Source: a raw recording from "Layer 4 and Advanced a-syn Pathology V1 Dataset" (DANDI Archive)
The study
Alpha-synuclein preformed fibrils, which seed Lewy-like aggregates, were injected into mouse primary visual cortex (V1). Neuronal calcium was then imaged there in vivo, in layer 4 at 3-6 months (Scnn1a-Cre:GCaMP8s mice) and at an advanced stage at 11-13 months (Thy1-jRGECO1a mice).

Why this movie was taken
It is one recording of many, not selected for its content. It shows V1 of live Thy1-jRGECO1a mouse 1159, 11 months after injection; the file does not say whether fibrils or control. The run is labelled DG, read as drifting gratings; stimulus times are not stored. Two-photon imaging of jRGECO1a, a red calcium indicator in excitatory neurons that brightens when they fire; it does not label aggregates. Left: fluorescence. Right: dF/F of the same field against each pixel's 30th percentile, 0% (black) to +50% (white); fine speckle is noise, embossed edges are tissue motion. An excerpt (raw frames 783-1382 of 1500, 10 Hz), 150 frames over 0-59.6 s, each averaging four raw frames (0.4 s), rigidly aligned and smoothed in time and space, so brief or faint events are blurred. Spatial scale not recorded; orientation may be rotated or mirrored.

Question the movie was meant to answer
What calcium activity, if any, occurs in excitatory neurons of this V1 field during the visual stimulation run, where and when?

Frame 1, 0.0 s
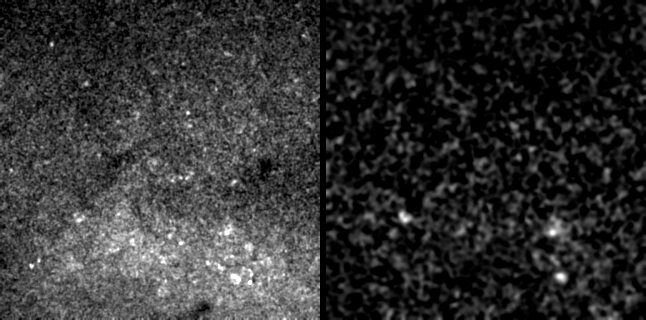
The excitatory neurons of this V1 field are mostly quiet at the start of the excerpt, with calcium raised at three separate sites. Each dF/F spot coincides with a bright, compact, soma-like structure in the fluorescence view, and none has the paired bright and dark edges of tissue movement, so these are probably neurons that have just fired or are still firing. One of the two neighbouring spots sits in a fainter halo, perhaps from its own processes or nearby neuropil.

In such neurons, spikes open voltage-gated calcium channels; calcium binds jRGECO1a, which brightens, then dims as pumps and exchangers clear the ion. In other Thy1-jRGECO1a mice the signal halves within 0.1-0.2 s of the last response (PMC6181368), so 0.4 s averaging and smoothing blur spikes together, and a signal lasting a second or more implies continued firing. Bright cell bodies are concentrated in one band of the field, which may reflect uneven expression, depth or optical access; the small dark gaps are probably blood vessels.

In healthy mouse V1, many excitatory neurons prefer particular grating orientations, so drifting gratings tend to recruit changing, sparse subsets. The study asks whether advanced alpha-synuclein pathology alters such activity, but this animal's treatment is unknown and aggregates are unlabelled. Without stimulus times, these three signals could be visually evoked or spontaneous.

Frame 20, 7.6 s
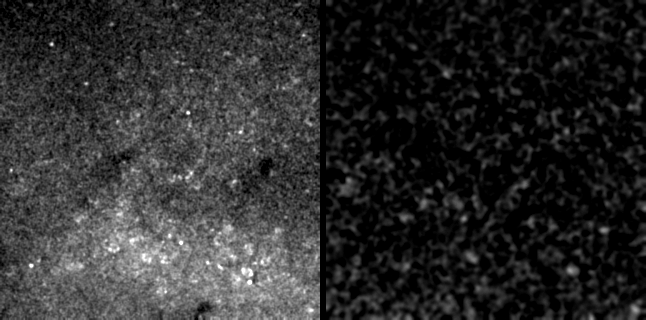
Different excitatory neurons take brief turns firing, and at least two of the three starting neurons fire again. The starting signals are gone by 1.2 s, as expected once spiking stops and calcium is cleared. Single sites then light up elsewhere: one beyond the bright band at 1.2 s, two far apart at 2.4 s, and a pair near mid-field at 4.0 s. The field is nearly silent at 5.2 s. At 5.6 s the cluster neuron active at the start is raised again, and from 6.4 s its neighbour fires strongly. A second starting neuron, at the far side of the band, joins at 6.8 to 7.2 s. By 7.6 s only a weak residue remains in the neighbour's ring-shaped soma, whose dark centre is probably the indicator-poor nucleus.

Active cells outside the band suggest that it marks expression or optical access rather than the limit of activity. The faint, diffuse rise of about 5% at 2.0 to 2.4 s is probably neuropil, because fixed bright structures do not brighten with it as they would if the whole image brightened. Several tiny bright points barely change, so they are probably indicator accumulations or lipofuscin rather than firing cells. Such turnover fits either changing gratings or spontaneous firing.

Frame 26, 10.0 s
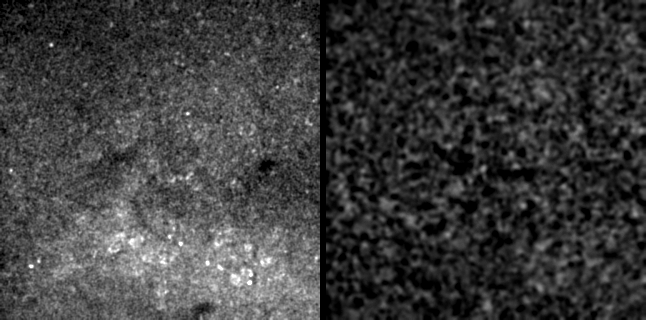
No strong, discrete firing appears in this interval; the clearest candidate is one weak signal outside the dense band. Calcium seems to rise faintly and diffusely there from 8.0 to 8.8 s, sharpens into a soma-sized spot at 9.2 and 9.6 s, and has mostly sunk into the background by 10.0 s. A neuron firing a few spikes, perhaps with nearby neuropil, would fit. The residue in the ring-shaped neuron fades after 7.6 s, consistent with calcium clearance.

By 10.0 s the dF/F is raised by about 5% across most of the field, without standout cells. Fixed bright structures neither blur nor sharpen measurably during this rise, so diffuse neuropil calcium explains it better than a change of depth. Moving gratings evoke such neuropil responses in mouse V1 (PMC5519560), though arousal could do the same. The weak spot peaks before most of the broad rise, so that rise does not account for it; at this size it remains an uncertain sign of firing.

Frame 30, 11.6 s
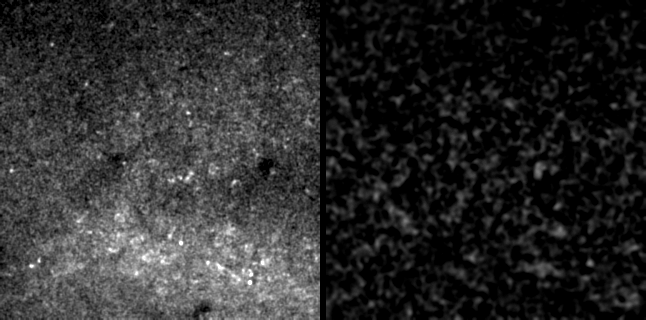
One excitatory neuron in the dense cluster fires a strong burst; it is one of the three that were active when the excerpt began. Its soma is at background at 10.0 s, jumps by 10.4 s and stays high at 10.8 s, as expected when spikes let calcium in faster than it is cleared. Part of its brightness rides on a field-wide rise, so the burst is not clearly larger than those of earlier neurons. A smaller soma-sized signal nearby grows over the same frames, and another near the field edge is raised at 10.4 and 10.8 s. These neurons may share input, but 0.4 s averaging cannot show whether they fired together.

By 11.2 s the main signal has collapsed to a faint residue. Fixed structures around it keep their contrast and position, so calcium clearance explains the loss better than defocus. The broad dF/F rise peaks at 10.4 s, about 7% above the usual level, and falls with the burst; because the fixed structures do not brighten with it, neuropil activity is the better reading. A thin, process-like line beside the soma is only slightly brighter at 11.2 to 11.6 s, too little to interpret. The weak mid-field spot at 11.6 s could be a few spikes.

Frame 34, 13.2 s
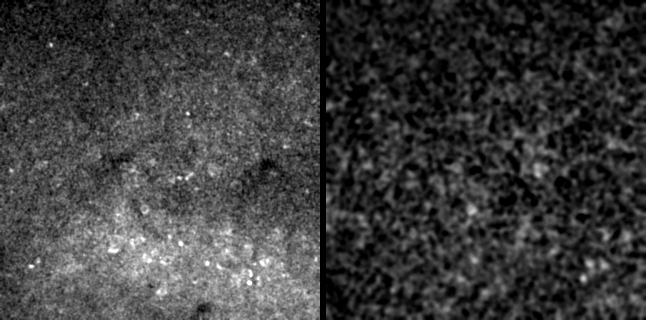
No excitatory neuron fires unmistakably in this interval, while the diffuse signal around them falls and then rises. From 12.0 to 12.4 s nearly the whole field sits at or below baseline, yet fixed bright structures keep their contrast and position, so low neuropil calcium explains the dip better than a displaced focal plane. One compact signal in the dense cluster stands out, growing from 11.6 s and staying raised through 12.8 s. A neuron firing repeatedly could hold calcium up this long, but the spot is small and sits among bright structures, so this is uncertain. A signal at the field edge at 12.4 and 12.8 s lies on the image border and is weaker evidence still.

By 13.2 s dF/F rises almost everywhere. Fixed structures start to lose a little contrast at the same time, so the tissue is probably beginning to move and the rise may mix neuropil calcium with movement. The modest mid-field and cluster spots that appear now are therefore weak evidence of spiking.

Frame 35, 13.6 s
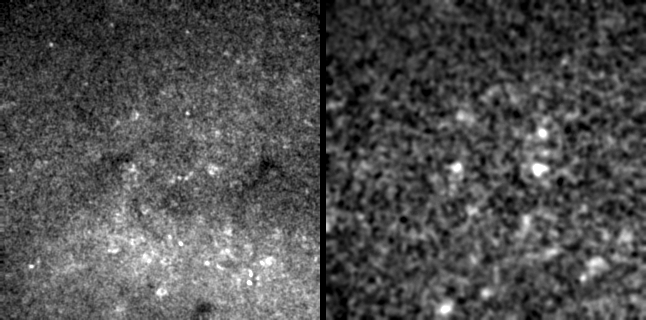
Several excitatory neurons now raise calcium within the same 0.4 s step, the most widespread set of discrete signals so far, together with the largest diffuse rise so far, about 12% above the usual level. The strongest is a mid-field soma that was modestly raised at 13.2 s and now brightens sharply in both views; a compact site close by and another across the mid-field rise from near background. More appear in and below the dense band, including a strong one on a ring-shaped soma below it. Spikes opening calcium channels within this step would explain such fast rises, and shared visual or arousal-related input could recruit scattered cells and neuropil together, though 0.4 s averaging cannot show synchrony.

The tissue moves at the same moment: the field jumps sideways and fixed structures lose nearly a tenth of their contrast, as in a small change of depth or blur. Arousal or body movement could drive both. That makes the weaker spots doubtful, but loss of focus does not explain strong, soma-sized brightening. The mid-field spot I called weak evidence at 13.2 s was therefore more likely the start of this neuron's response.

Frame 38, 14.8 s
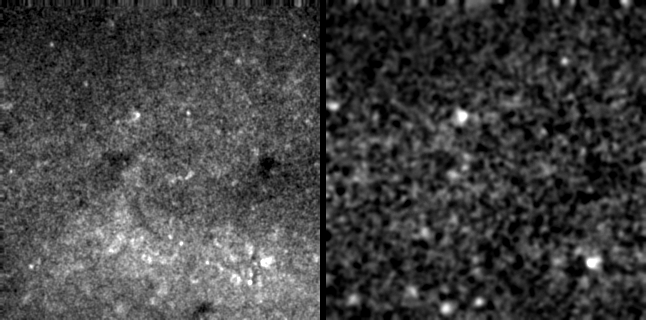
The group of raised signals breaks up, but three excitatory neurons keep firing. One soma in the dense cluster, already raised at 13.6 s, is stronger at 14.0 and 14.4 s and slightly smaller at 14.8 s. A second, beyond the band, climbs more gradually and is strongest at 14.8 s. The third, the ring-shaped soma below the band, peaks at 14.0 s with one of the largest rises of the group and remains clearly raised at 14.8 s. Repeated spiking would hold calcium up this long by replacing what pumps and exchangers remove. The strong mid-field soma instead weakens at 14.0 s and is almost gone by 14.4 s; its compact neighbour peaks at 14.0 s and outlasts it by about one step.

The tissue is still displaced sideways, and fixed structures have lost about a tenth of their contrast. Defocus may therefore hasten the mid-field losses, but the three sustained signals persist while the general dF/F falls, favouring activity. Smaller spots below the band and at the field edge remain uncertain.

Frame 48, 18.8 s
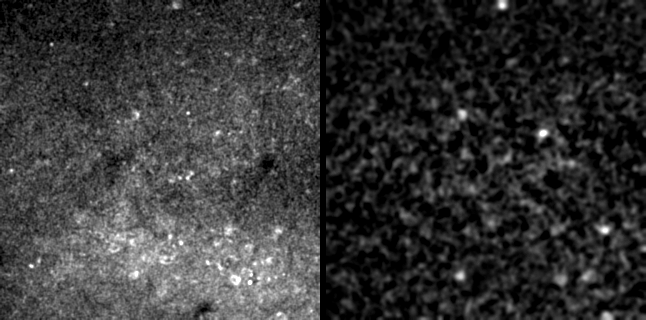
Firing moves on to new excitatory neurons and briefly widens across the mid-field. The dense-cluster soma has declined to a small spot by 15.6 s, as expected once spiking slows and calcium is cleared; the sustained signals beyond and below the band weaken more slowly. From 16.0 s a small compact site beyond the band flares, peaks at 16.8 s and is gone by 18.0 s, while a ring-shaped soma in the band brightens and is still raised at 17.6 s.

Between 16.4 and 17.6 s several mid-field sites rise over a diffuse increase, the strongest beside the dark, vessel-like gap at 17.2 s; most collapse by 18.0 s. Shared visual or arousal-related input could recruit them. The site across the gap that fired at 13.6 s is raised again, now elongated.

Fixed structures are still blurred at 16.0 s but regain their usual contrast by about 17.2 s, so the tissue has settled. One compact mid-field site stays high from 16.4 s through this recovery, making it a good candidate for repeated spiking. With focus steady, a spot in the cluster that appears at 18.4 s and is strong at 18.8 s is also probably a neuron firing; the one at the field border is less certain.

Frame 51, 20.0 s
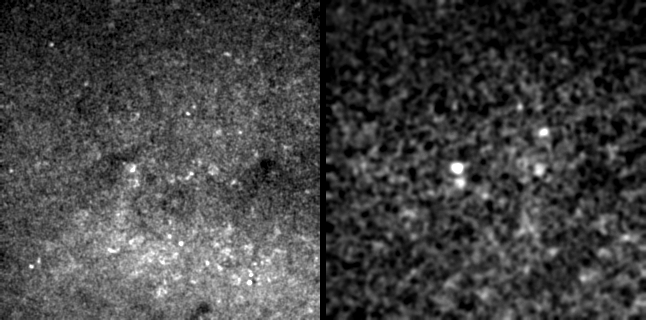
Firing shifts to a pair of adjacent mid-field sites beside the dark, vessel-like gap. Both are faint at 19.6 s, then jump by 20.0 s; the larger is the strongest signal of the interval, brightens clearly in the fluorescence view too, and is the same site that was raised at 13.6 s and around 16.4 to 17.6 s. Spike-driven calcium entry would explain so steep and compact a rise, and its return suggests one neuron driven repeatedly. Shared input could recruit both, or the smaller spot may be a process or out-of-focus part of the same cell.

The scattered signals of 18.8 s weaken together at 19.2 s as dF/F falls across the field, while fixed structures keep their contrast, so calcium clearance in cells and neuropil explains the fall better than defocus. By 20.0 s a broad rise of about 7% returns, again without change in those structures, which favours neuropil calcium. The compact mid-field site active since 16.4 s dips, then recovers by 20.0 s, which fits renewed spiking, though the broad rise may inflate it. A weaker spot nearby, at the soma that led at 13.6 s, remains uncertain.

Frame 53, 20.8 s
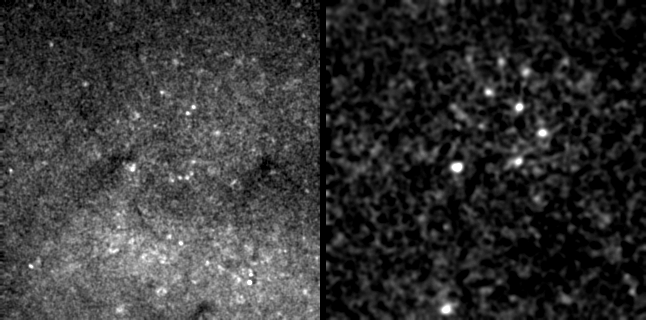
Two mid-field sites keep calcium high while the tissue moves, and that movement may explain part of the apparent spread of activity. The larger soma beside the vessel-like gap reaches the largest rise in the excerpt so far, over 80% above its surroundings, and stays strong through 20.8 s; the compact site active since 16.4 s also persists. Both outlast the fall in dF/F across the band, so continued spiking replacing cleared calcium is the best reading. The larger soma's small neighbour fades at 20.4 s and is gone by 20.8 s, as calcium clearance or defocus would produce.

New signals build up from 20.4 s, mostly beyond the band. Several are only about 60% as wide as the firing somata, and they appear as fixed structures lose about 5% of their contrast and the field shifts slightly. One is the point that flared at 16.8 s. They could be indicator accumulations entering focus, or small processes or partly focused cells carrying calcium; their large rises do not settle which. An elongated mid-field signal is equally open. The soma-sized spot that grows below the band is the ring-shaped soma active from 13.6 s, so renewed firing there is likely.

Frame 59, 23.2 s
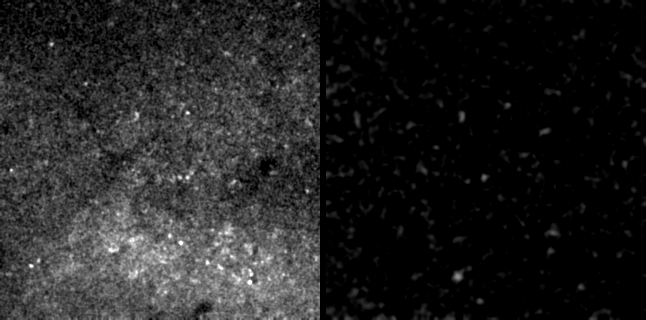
The excitatory neurons fall quiet in sequence, ending the run of mid-field firing. The larger soma beside the vessel-like gap shrinks sharply by 21.2 s and is a faint residue at 21.6 s. The compact site active since 16.4 s fades more slowly, leaving a weak trace through 22.8 s. Such staggered, graded losses fit spiking that stopped at different times, followed by calcium clearance. The ring-shaped soma below the band also declines over several steps; the tissue is still settling back, so clearance and defocus could both contribute.

Two tiny points beyond the band behave differently: one vanishes almost completely by 21.2 s, while the other peaks then and disappears abruptly after 21.6 s. Their separate timing fits brief calcium signals as well as small structures leaving focus.

The slight, diffuse rise at 22.4 s lacks standout cells and reverses to the lowest dF/F so far by 23.2 s. Fixed structures hold their contrast through this rise and fall, so it is more likely a neuropil signal than refocusing. A weak spot low in the band, present from 22.4 s, is the only new candidate for firing.

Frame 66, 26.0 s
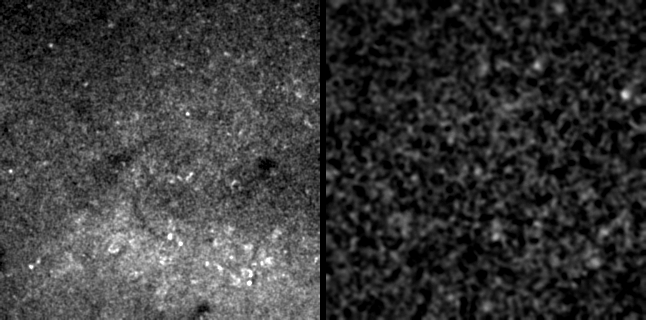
The excitatory neurons move from near silence to a few scattered signals, the clearest in a soma near the field edge beyond the band. This soma is barely raised at 25.2 s, jumps by 25.6 s and stays high but more compact at 26.0 s, brightening in fluorescence too. Sustained spike-driven calcium entry is the likeliest cause. A corner site flares at 24.8 s and is gone by 25.6 s, like a brief burst followed by clearance, though its border position calls for caution. The weak candidate low in the band persists from 22.4 to 24.0 s, then disappears.

A mid-field spot peaks at 25.2 to 25.6 s, and another beyond the band at 25.6 s; both weaken by 26.0 s. Meanwhile dF/F climbs gradually almost everywhere. Fixed structures keep the same contrast and position throughout, so diffuse neuropil calcium explains this climb better than returning focus; it may still inflate the weaker spots. The edge soma stands out against it.

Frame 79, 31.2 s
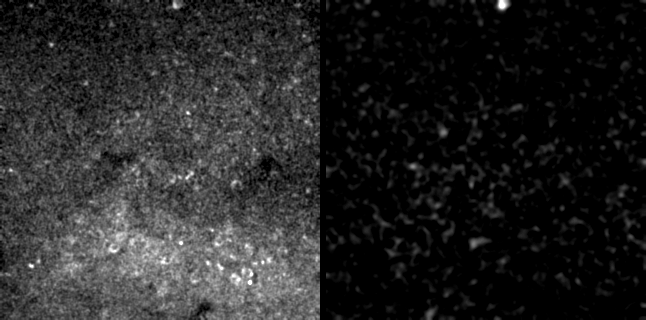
Two neighbouring excitatory neurons in the dense cluster fire a clear, overlapping response, joined by a third at the field border. Before this, the edge soma falls to background by 26.8 s, and at 26.4 s two neurons that fired around 7 s, one in the cluster and one at the far side of the band, are raised again. Compact signals beyond the band at 28.4 to 28.8 s are mostly gone by 29.6 s; fixed structures lose up to a tenth of their contrast between 28 and 30 s, so points crossing focus would fit these as well as brief firing.

By 29.6 s one cluster soma is strong and the second is rising; both are bright at 30.4 s in fluorescence too, then drop to background by 31.2 s. Both have fired before: the first at 2.4 and 14 s, the second at the start and near 10 s. Focus is recovering as they fall, so calcium clearance explains the loss best. The border neuron stays strong through that fall, favouring sustained firing.

Broad rises have now come at roughly 4 s spacing for much of the excerpt, near 2, 10, 14, 18, 22, 26 and 30 s. A repeated grating driving the neuropil would explain this; assigning single cells to it would need stimulus times.

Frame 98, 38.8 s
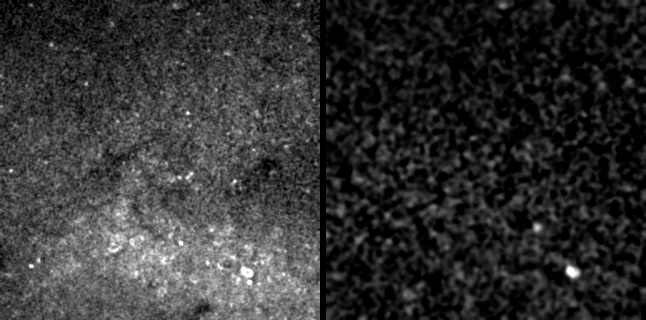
Firing here is sparse and comes in separate turns, with one mid-field excitatory neuron active twice. The border neuron has fallen to a faint residue by 32.4 s, as clearance after spiking would produce, and a mid-field soma and a close neighbour are raised instead. By 33.6 s the first has weakened more than the second, so the two probably belong to different cells or compartments. At 34.4 s the edge soma that fired near 26 s and a cluster soma that fired near 30 s are modestly raised. The mid-field pair is at background at 35.2 s, but its first site is strongly bright again at 36.4 s, in fluorescence too, with the neighbour following weakly at 36.8 s, and it is quiet by 37.6 s. Cluster somata look similar through 35.2 to 37.6 s, so renewed spiking explains this better than defocus. The repeat could follow a recurring grating or be spontaneous.

By 38.4 s a ring-shaped soma in the dense cluster fills in and at 38.8 s it is brighter still, probably a burst; the same soma fired near 7 s. Fixed structures keep their contrast, so focus does not explain this large, local rise. The weaker spot nearby overlies a tiny bright point, so it is doubtful.

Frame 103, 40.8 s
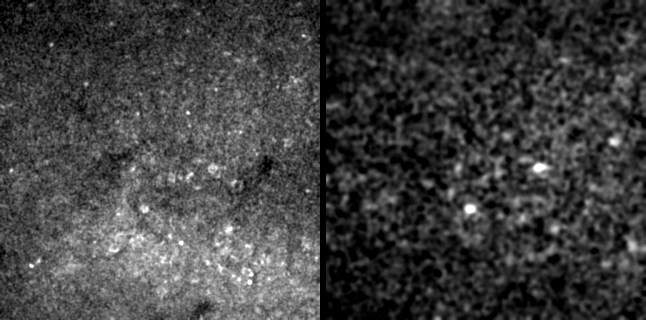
Firing passes from the dense-cluster neuron to mid-field and band-edge excitatory neurons. The cluster soma's calcium falls in steps, still strong at 39.2 s, a weak ring-shaped residue at 39.6 s and at background by 40.0 s. Its ring, with a dark, probably nuclear centre, stays visible throughout, so calcium clearance explains the loss better than defocus and supports the burst reading at 38.8 s. The mid-field neuron that fired near 33 and 36.5 s is raised a third time at 39.6 and 40.0 s, more weakly, then fades. Three turns some 3 to 4 s apart suggest a neuron driven by a recurring input, though three events cannot prove it.

By 40.8 s two separate somata are strongly raised, in fluorescence too. The one at the upper edge of the band starts rising at 40.4 s and last fired near 4 s; the mid-field one jumps mostly in the last step and is the soma that led the broad response at 13.6 s. A weaker site beyond the band also grows. Diffuse dF/F rises by about 6% at the same time while fixed structures keep their contrast and position, so shared visual or arousal-related input to cells and neuropil fits better than refocusing. Weaker spots remain doubtful.

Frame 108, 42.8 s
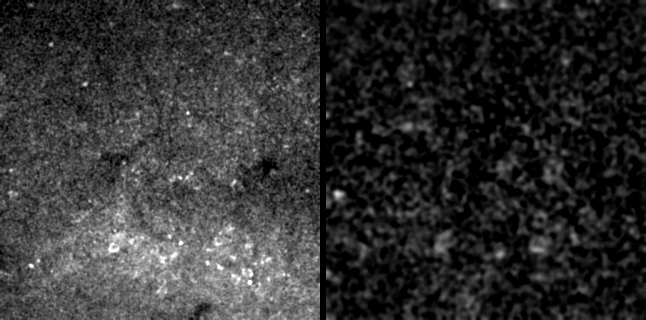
The two firing excitatory neurons fall silent one after the other, and firing becomes sparse by 42.4 s. The band-edge soma is still strong at 41.2 s but only a trace at 41.6 s, whereas the mid-field soma stays bright through 41.6 s and drops to a weak residue at 42.0 s. Fixed structures keep their contrast throughout, so this staggered loss fits spiking that stopped at different times and calcium clearance, not a shift in focus.

The weaker site beyond the band fades by 41.2 s. Another there and one at the field border persist through 41.6 s, perhaps from modest firing, then fade or disappear. At 42.0 to 42.4 s a site on the other side of the field beyond the band is moderately raised; it is the one that fired at 2.4 s.

The diffuse dF/F stays high until 42.4 s and drops by 42.8 s with focus unchanged, as a neuropil signal subsiding would. At 42.8 s a compact signal appears at the opposite border, and diffuse patches lie over somata in the band. The compact one is the better candidate for firing.

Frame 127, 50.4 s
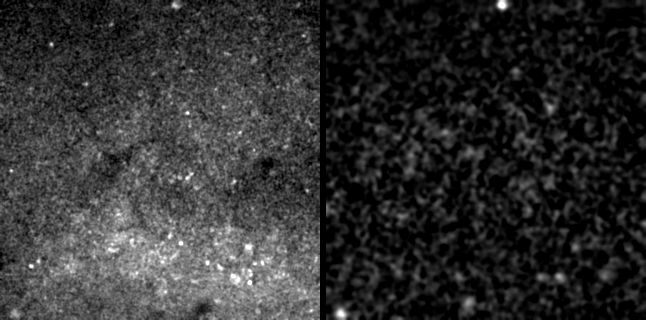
The excitatory neurons return to sparse, separate turns of firing, with quiet gaps between them. The border signal and diffuse band patches of 42.8 s are gone by 44.0 s. The edge soma that fired near 26 s is strong at 44.8 to 45.2 s and fading at 46.4 s. By then a dense-cluster neuron, the one that led the pair at 30 s, is strongly raised, and it is silent by 48.0 s. Both stand out in fluorescence too, and neighbouring cluster structures look similar from 45.2 to 48.0 s, so spiking explains these signals better than refocusing. The diffuse rise at 46.4 s comes while fixed structures keep their contrast and falls in step with the roughly 4 s rhythm of broad rises, so recurring visual drive of the neuropil is likely.

After near silence at 48.0 and 49.2 s, two widely separated border sites are bright by 50.4 s, one from 50.0 s. The field is not displaced then, so these are probably firing neurons rather than movement at the edges; one is the border site that fired near 30 s. The cluster neuron active at the start is modestly raised as well. Weaker spots below the band are less certain.

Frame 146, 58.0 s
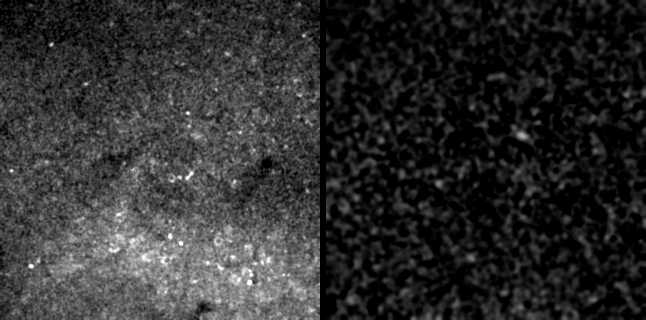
The excitatory neurons fire little in this interval, and the clearest signals sit at the field borders. Both border sites of 50.4 s are at background by 51.6 s, as brief bursts followed by calcium clearance would produce. A third site, at another corner, is raised at 51.6 s and still weakly so at 52.8 s. One of the first two is bright again by then; the field shows no displacement and fixed structures keep their contrast, so a second burst is the best reading. At 53.6 s the mid-field neuron that fired between 32 and 40 s is modestly raised once more.

Two weak spots below the band at 54.4 s ride on a broad rise and are gone by 55.6 s, when dF/F falls across nearly the whole field. The fall completes another turn of the roughly 4 s rhythm with focus unchanged, so it probably reflects neuropil drive ending rather than silencing of the neurons.

At 57.6 s a ring-shaped soma in the band that fired near 17 s is modestly raised, and it is fading at 58.0 s. A second, slightly elongated signal beyond the band spans both frames and is visible in fluorescence too. A few spikes in each neuron would fit.

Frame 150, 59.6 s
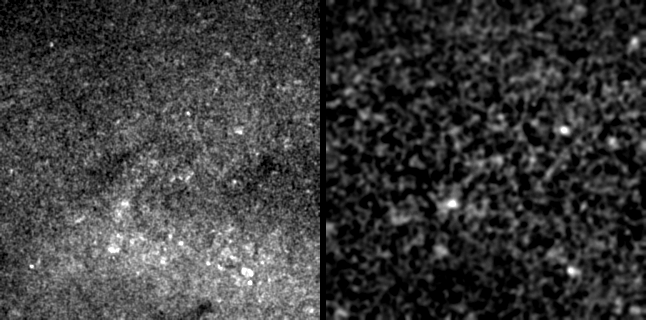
The excitatory neurons end the excerpt with firing recruited in sequence at three well-separated sites. A dense-cluster soma, the one that fired near 7 and 39 s, is weakly raised at 58.4 s, strong by 58.8 s and still bright at 59.6 s, so repeated spiking probably replaces the calcium being cleared. A second soma, at the upper edge of the band, jumps at 59.2 s and persists; a third, beyond the band, rises almost entirely in the last step at the site active at 1.2 s. All three also brighten in fluorescence. A weaker cluster spot peaks at 58.8 s and then fades, and the far-band neuron active at the start is modestly raised at 59.2 s.

The modest signal of 58.0 s is nearly gone by 58.4 s while nearby tiny points stay clear, which favours a few spikes over refocusing.

By 59.6 s dF/F rises broadly while fixed structures keep their contrast, so neuropil calcium is likelier than a depth shift. The third response rests on the final frame alone, which is noisier, so it and a new border spot are less secure. The staggered onsets argue against one common trigger; recurring gratings probably drive the neuropil, but these cells cannot be assigned to them.

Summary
Excitatory neurons here report recent spiking: calcium enters through voltage-gated channels, binds jRGECO1a, then is cleared. Few cells were raised at once, but many took repeated turns. Three sites were raised at 0.0 s and gone by 1.2 s; at least two of these fired again by 7.2 s, and one burst again at 10.4-10.8 s. The widest discrete recruitment, with the largest diffuse rise (about 12%), came at 13.6-14.0 s; three somata then stayed active through 14.8 s. Mid-field sites were raised repeatedly around 16.4-20.8 s, then faded in sequence by 23.2 s. Sparse turns followed: a cluster pair at 30.4 s, one mid-field site three times (about 33, 36.5 and 40 s), a cluster burst at 38.8 s, and two somata at 40.8 s that fell silent one after the other. After more quiet gaps, three sites became active in sequence from 58.4 to 59.6 s. Beneath this, the diffuse signal rose and fell about every 4 s. Clear tissue movement or defocus was limited to about 13-16, 20-21 and 28-30 s.

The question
Largely answered. Calcium activity does occur at two levels. Sparse, soma-sized signals, usually lasting from under a second to a few seconds, appear in the dense cluster, across the mid-field and beyond the bright band; the most secure fall at steady focus, at 6.4-7.2, 30.4, 32.4-33.6, 36.4, 38.8-41.6, 45-47, 50.4 and 58.4-59.6 s. Those at 13.6-14.8 and 20.0-20.8 s are strong but partly overlap movement. Second, the diffuse signal carries a 4.0 s rhythm of about 2% of local brightness, strongest near 2 s in each cycle. The same period appears in two other grating recordings of this dataset and not in a spontaneous one, so it is probably stimulus-driven neuropil calcium, as moving gratings evoke in other mice (PMC5519560). It scales with tissue brightness, unlike leaked screen light, and hardly changes the contrast of fixed structures, unlike refocusing. Locking of single cells to it was inconclusive without stimulus times. Tiny points and the weakest border spots are not secure. The movie says nothing about pathology, since treatment is unknown and aggregates are unlabelled.

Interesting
1. The neuropil follows the 4 s cycle more reliably than the cells do, and more weakly here (30% of the detrended fluctuation) than in the two other grating mice (56-60%). Movement, arousal or depth could explain the difference, and so could treatment. Confidence in the rhythm is high, in its visual cause moderate. Stimulus times and known treatment would test it.

2. The broadest recruitment, at 13.6 s, and the largest single-soma rise, near 20.4 s, coincide with tissue movement, and the site beside the vessel-like gap, another mid-field site and a soma below the band are raised both times. Arousal or locomotion could drive cells and movement together, or a shifted plane could reveal the same cells. I am fairly sure of the movement, unsure of the link. Tracking running and pupil, with a calcium-independent reference fluorophore, would separate these.

3. Several tiny bright points persist from 0.0 to 59.6 s with little change. They may be age-related autofluorescence or jRGECO1a trapped in lysosomes, as reported in these and other mice (PMC6181368, PMC4846379). That they are not firing somata is fairly secure; their identity is not. Spectral imaging, unlabelled littermates and lysosomal staining would test it.

